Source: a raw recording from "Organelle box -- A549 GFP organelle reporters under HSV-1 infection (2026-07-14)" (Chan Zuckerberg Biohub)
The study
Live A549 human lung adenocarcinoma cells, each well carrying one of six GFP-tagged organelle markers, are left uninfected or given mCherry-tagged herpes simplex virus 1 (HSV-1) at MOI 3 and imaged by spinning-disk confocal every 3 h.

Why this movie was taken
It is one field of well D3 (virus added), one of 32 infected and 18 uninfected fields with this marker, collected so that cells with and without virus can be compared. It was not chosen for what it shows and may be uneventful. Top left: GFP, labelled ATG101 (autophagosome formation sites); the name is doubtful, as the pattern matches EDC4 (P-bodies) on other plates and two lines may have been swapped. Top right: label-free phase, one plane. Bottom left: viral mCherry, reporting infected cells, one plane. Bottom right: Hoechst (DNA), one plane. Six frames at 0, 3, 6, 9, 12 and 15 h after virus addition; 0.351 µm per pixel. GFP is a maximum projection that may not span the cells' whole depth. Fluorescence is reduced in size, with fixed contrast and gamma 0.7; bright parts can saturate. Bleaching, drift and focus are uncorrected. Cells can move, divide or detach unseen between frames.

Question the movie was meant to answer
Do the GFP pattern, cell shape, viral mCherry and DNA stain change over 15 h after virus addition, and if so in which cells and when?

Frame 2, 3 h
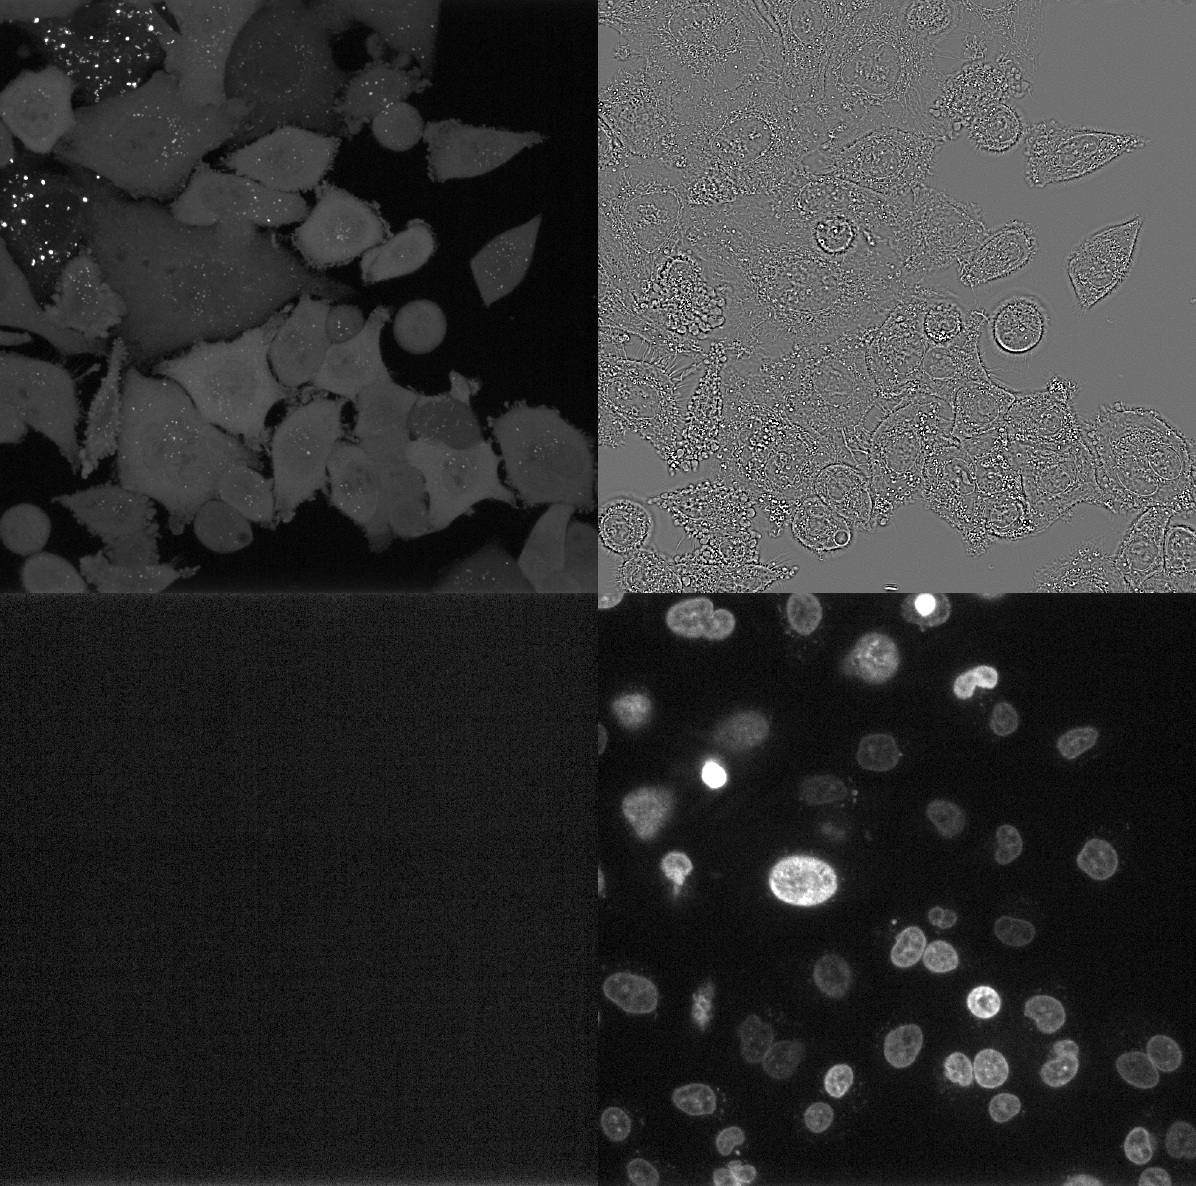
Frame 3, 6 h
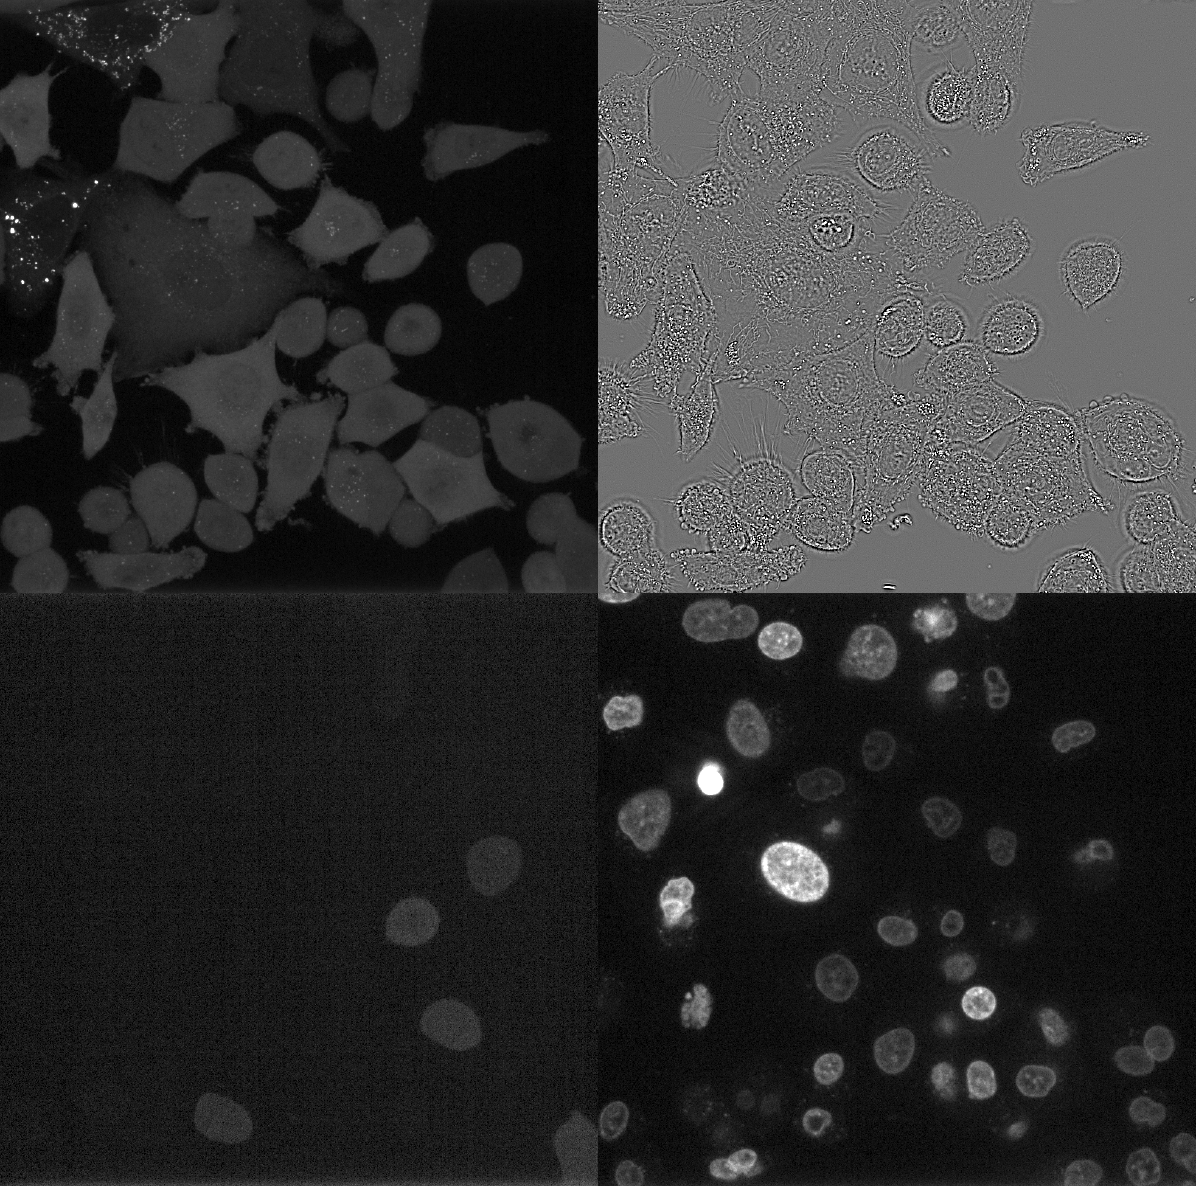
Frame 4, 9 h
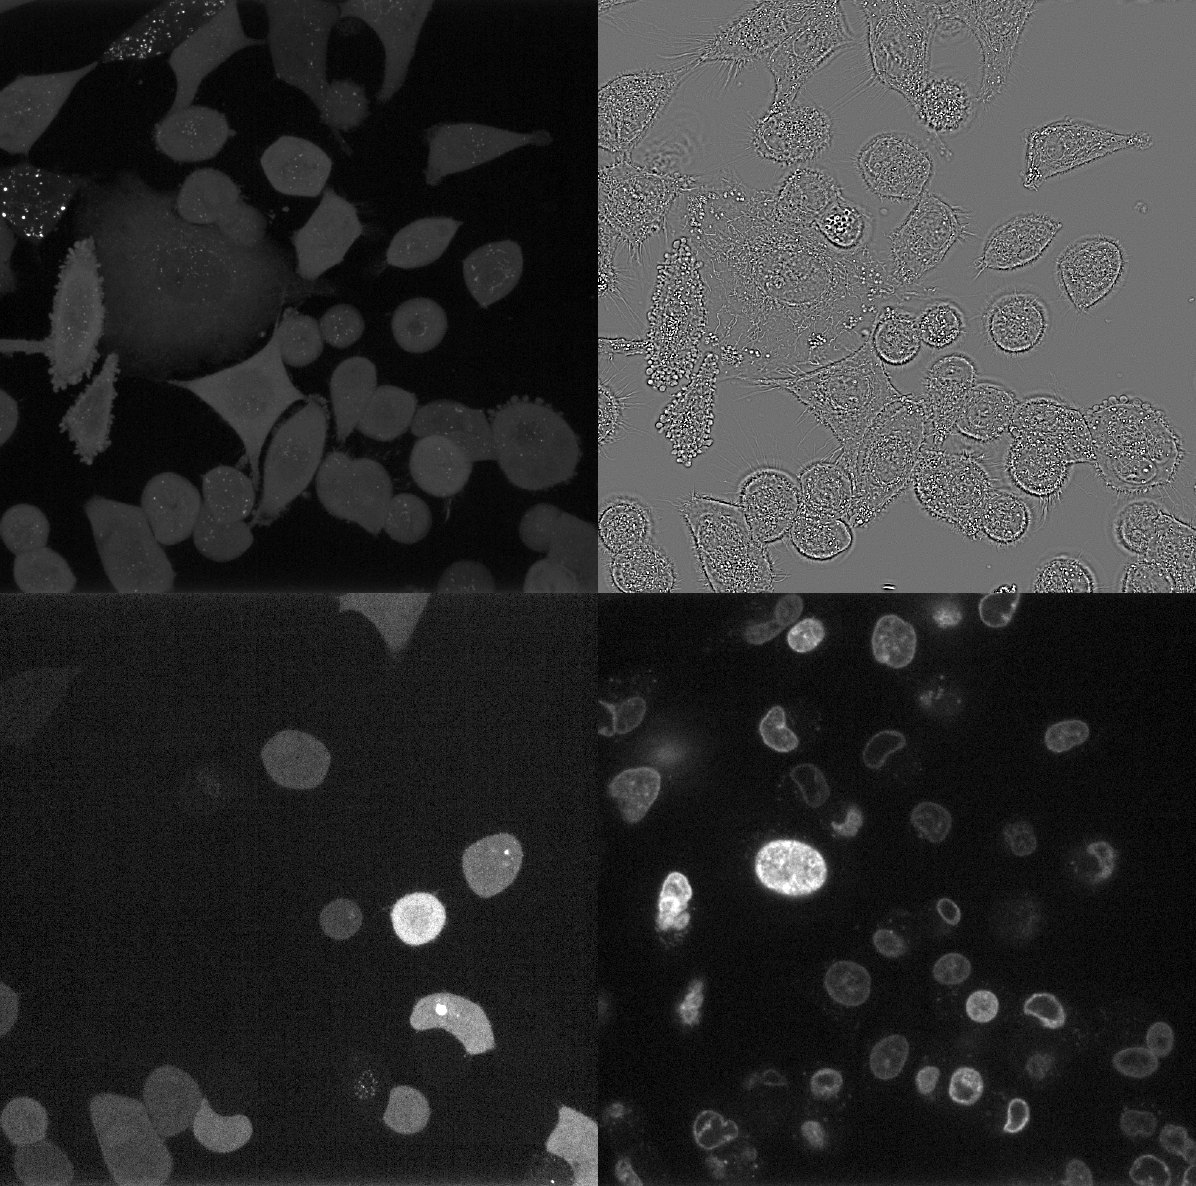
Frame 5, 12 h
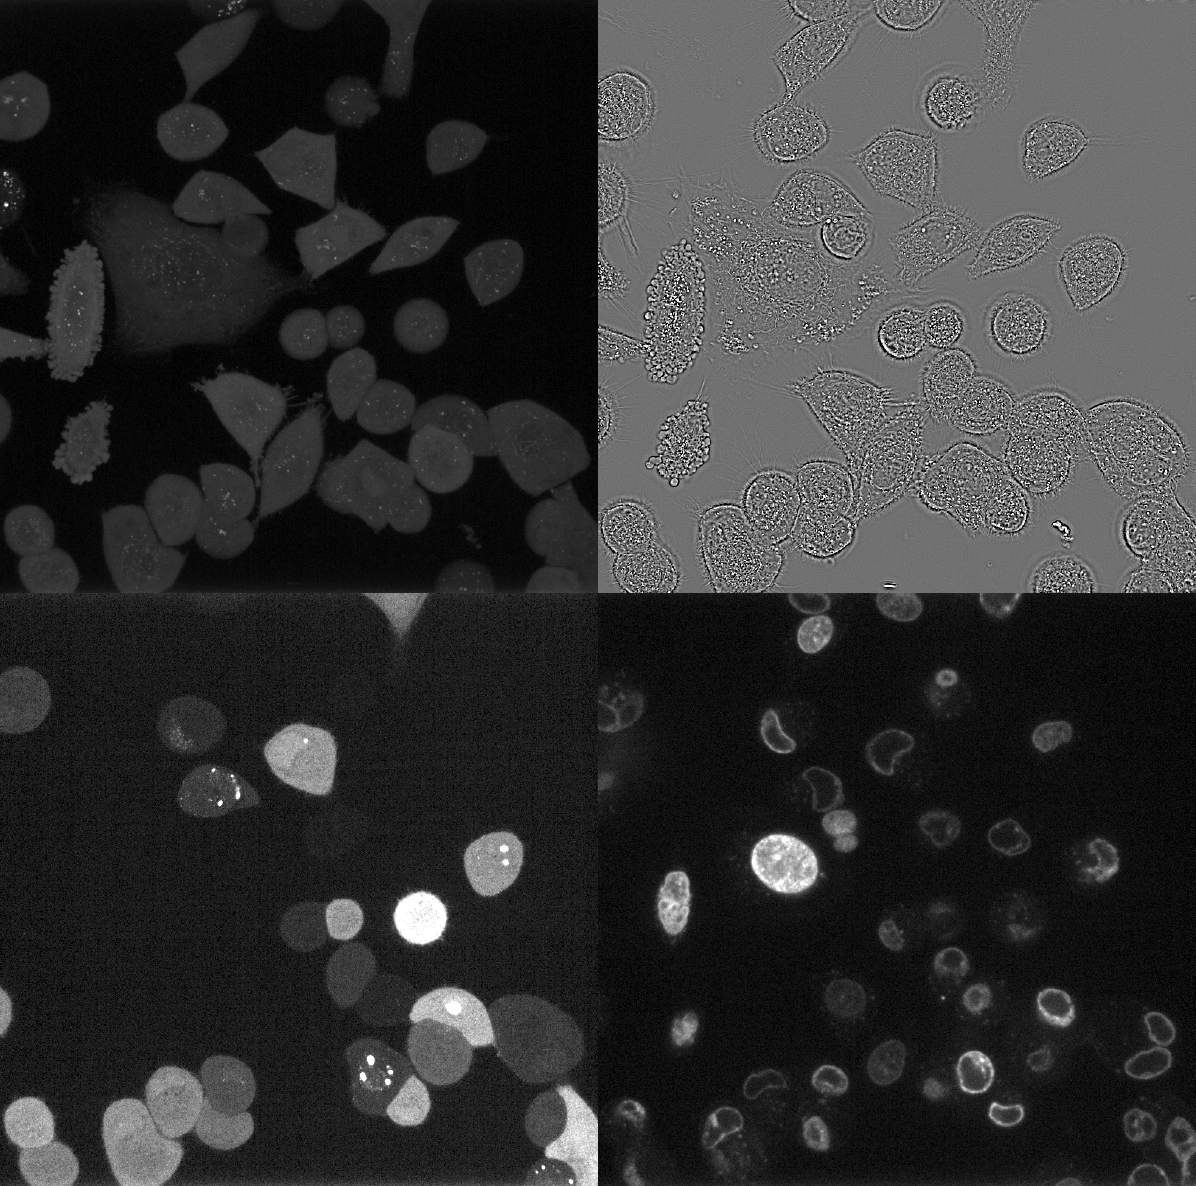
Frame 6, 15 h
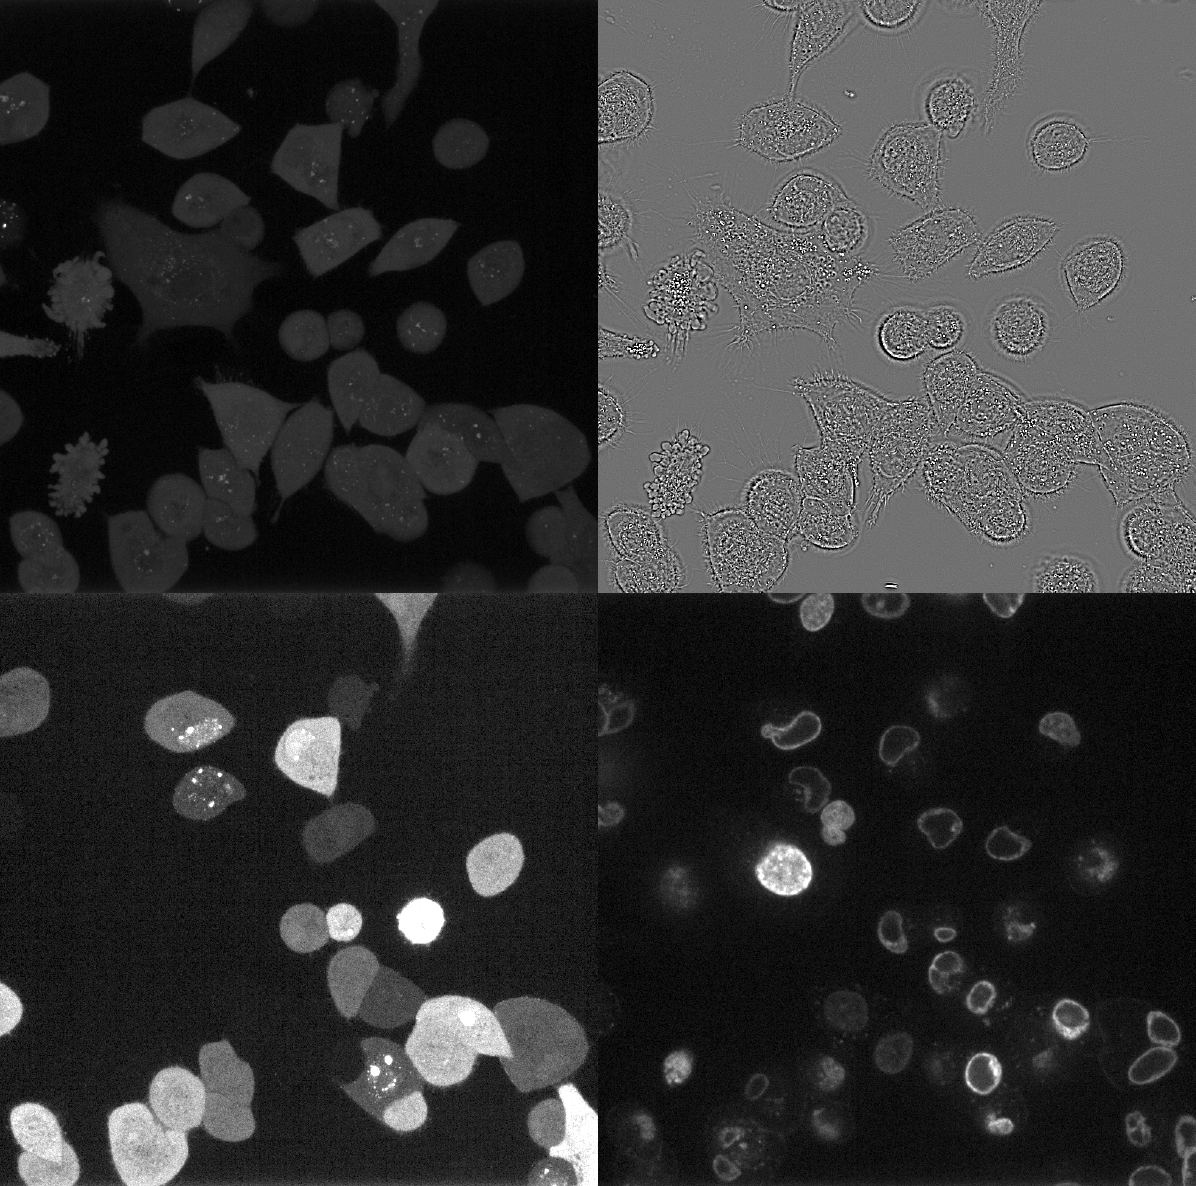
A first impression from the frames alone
Chromatin moves to the nuclear rim in a cell that never shows the viral reporter. Frames: its Hoechst is confined to a rim at 12 and 15 h while mCherry stays at background. Earlier notes found no such nucleus in the uninfected fields examined. Inference: it is probably infected, with chromatin remodelled before reporter expression, or infection stalled before the reporter's kinetic class. A virus particle lacking a working tag, or degeneration, could also do this. If common, the reporter undercounts infected cells.

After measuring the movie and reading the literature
Infected-looking hollow nucleus without the viral reporter signal
One cell in a herpes-treated dish pushed its DNA to the nuclear rim, as infected neighbours do, yet showed no red viral reporter in two pictures three hours apart; it was the only one of 71 linked pairs of pictures of intact hollow nuclei to end without red.

What cannot be tested here comes first: there is no stain for viral DNA or other viral proteins, no frame after 15 h, one mCherry plane, and no record of which promoter drives the reporter. The cause is therefore inferred.

What is seen is solid, for one cell. Its nucleus was evenly stained to 9 h (rim/core 1.0-1.1), then hollow at 12 h (3.6) and 15 h (4.8), while nuclear area grew from 958 to 1359 px. The rim is smooth and the cell attached and GFP-filled. mCherry contrast was -0.2 and -2.2, against 1.5, SD 1.7, in 628 reporter-free nuclei. Bright neighbours do not explain this: across the cell's own outline mCherry stepped by -1.9 and -2.5, while a neighbour that hollowed in the same interval stepped by 13.9 and then 104.

Rim chromatin is what HSV-1 replication compartments produce (PMC6832731). It appeared in 109 nucleus-frames in four infected fields and in 0 of 442 in two uninfected fields. Infection is thus likely (85%), but the ratio also passed an apoptotic nucleus without mCherry, so degeneration keeps about 10%.

Is the darkness just timing? I first expected so, and the count is mixed. In 46 intact linked hollowing events, mCherry was already present one frame earlier in 21, first seen with hollowing in 19, seen later in 5, and never in one, this cell. So hollow before red does occur, but in a minority, some of them borderline. Of 71 intact hollow links to a next frame, 70 ended red; this cell is the exception. That count speaks against simple lateness, yet one cell watched for two frames cannot exclude it (40%). Arrest after DNA replication, or a virus with a defective tag, together take 45% and cannot be separated.

A weaker second candidate in well C3 was hollow by eye at 15-18 h and dark, but its ratio was 1.8, below the cut-off. I do not claim a class of cells, and large undercounting by the reporter is not supported.

Image handling is unlikely to have made this. Hoechst and mCherry are single planes, not projections; the Hoechst is unsaturated. A single plane could hide mCherry only if it misses the cell. Display reduction, gamma and 8-bit depth could hide a very faint signal. The 3-h excerpt limits the ordering.

mCherry-negative infected stages are known from a gC-mCherry virus (PMC7948757), and abortive reporter-negative infection from ICP4-YFP (PMC6570482). What remains new is one hollow, dark cell. Staining for ICP4, ICP8 and viral DNA, with denser and longer imaging, would decide.

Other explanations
Degeneration or another non-viral nuclear change: about 10%. For: an apoptotic nucleus (C3_7, 399,318) scored ratio 2.7 without mCherry, so the ratio alone can mislead. Against: smooth closed rim, enlarging nucleus, steady shape, no blebs. Optical, focus or segmentation artefact: about 3%. Against: visible in the raw crop in two frames; full and hollow nuclei coexist in the same plane. mCherry only in another plane: about 2%. Against: a cell-filling reporter should appear in the plane that cuts the nucleus, provided the mCherry and Hoechst planes match, which I could not verify. Wrong cell linked between 9 and 12 h: unlikely, shape and place persist, and it would not alter the hollow, dark state at 12 and 15 h.

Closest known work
Nearest: PMC6832731 (opened, passages read): live EYFP-ICP4 HSV-1 with Hoechst; replication-compartment growth and chromatin marginalization are concurrent. Same nuclear phenotype; differs because cells were identified by an immediate-early viral protein, and no reporter-negative hollow cell appears in the passages read. PMC7948757 (opened, passages read): eYFP-ICP0/gC-mCherry virus; mCherry appears only in stage 3, so infected mCherry-negative stages are known; the passages read do not tie them to Hoechst hollowing, and the reporter may differ from this one. PMC6570482 (opened, passages read): ICP4-YFP-negative cells are abortively infected, and some ICP4-positive cells abort before replication compartments; that is an earlier block than a hollow nucleus suggests. PMC10901367 (opened, passages read): fluorescence-negative neurons may be infected but silenced. PMC5378911, PMC5473834, PMC8673650: not opened, abstracts only, chromatin marginalization. Left as new: one cell with a hollow nucleus and no detectable reporter over two frames.

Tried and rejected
My first reading, that hollowing before the reporter is the usual order, was rejected: it held in only 5 of 46 intact linked events. Depressed contrast from bright neighbours: tested with the outline step and late empty places, no hidden signal. Repeated frames: none. Ratio without visual check: rejected, an apoptotic nucleus passed. Large undercounting: not supported; by a check, 2 of 22 low-mCherry objects at the last frames looked hollow, only 1 of them above ratio 2, and several of the 22 were apoptotic, out of focus or not nuclei. Limits: merged and edge nuclei are missed, 16 hollow detections had no earlier link, the 3-h spacing blurs order, and fields of one well may overlap. Some of the 5 'hollow first' nuclei are borderline (ratios 2.1-2.6, contrasts 2.7-5.7 against a 5.9 cut-off).

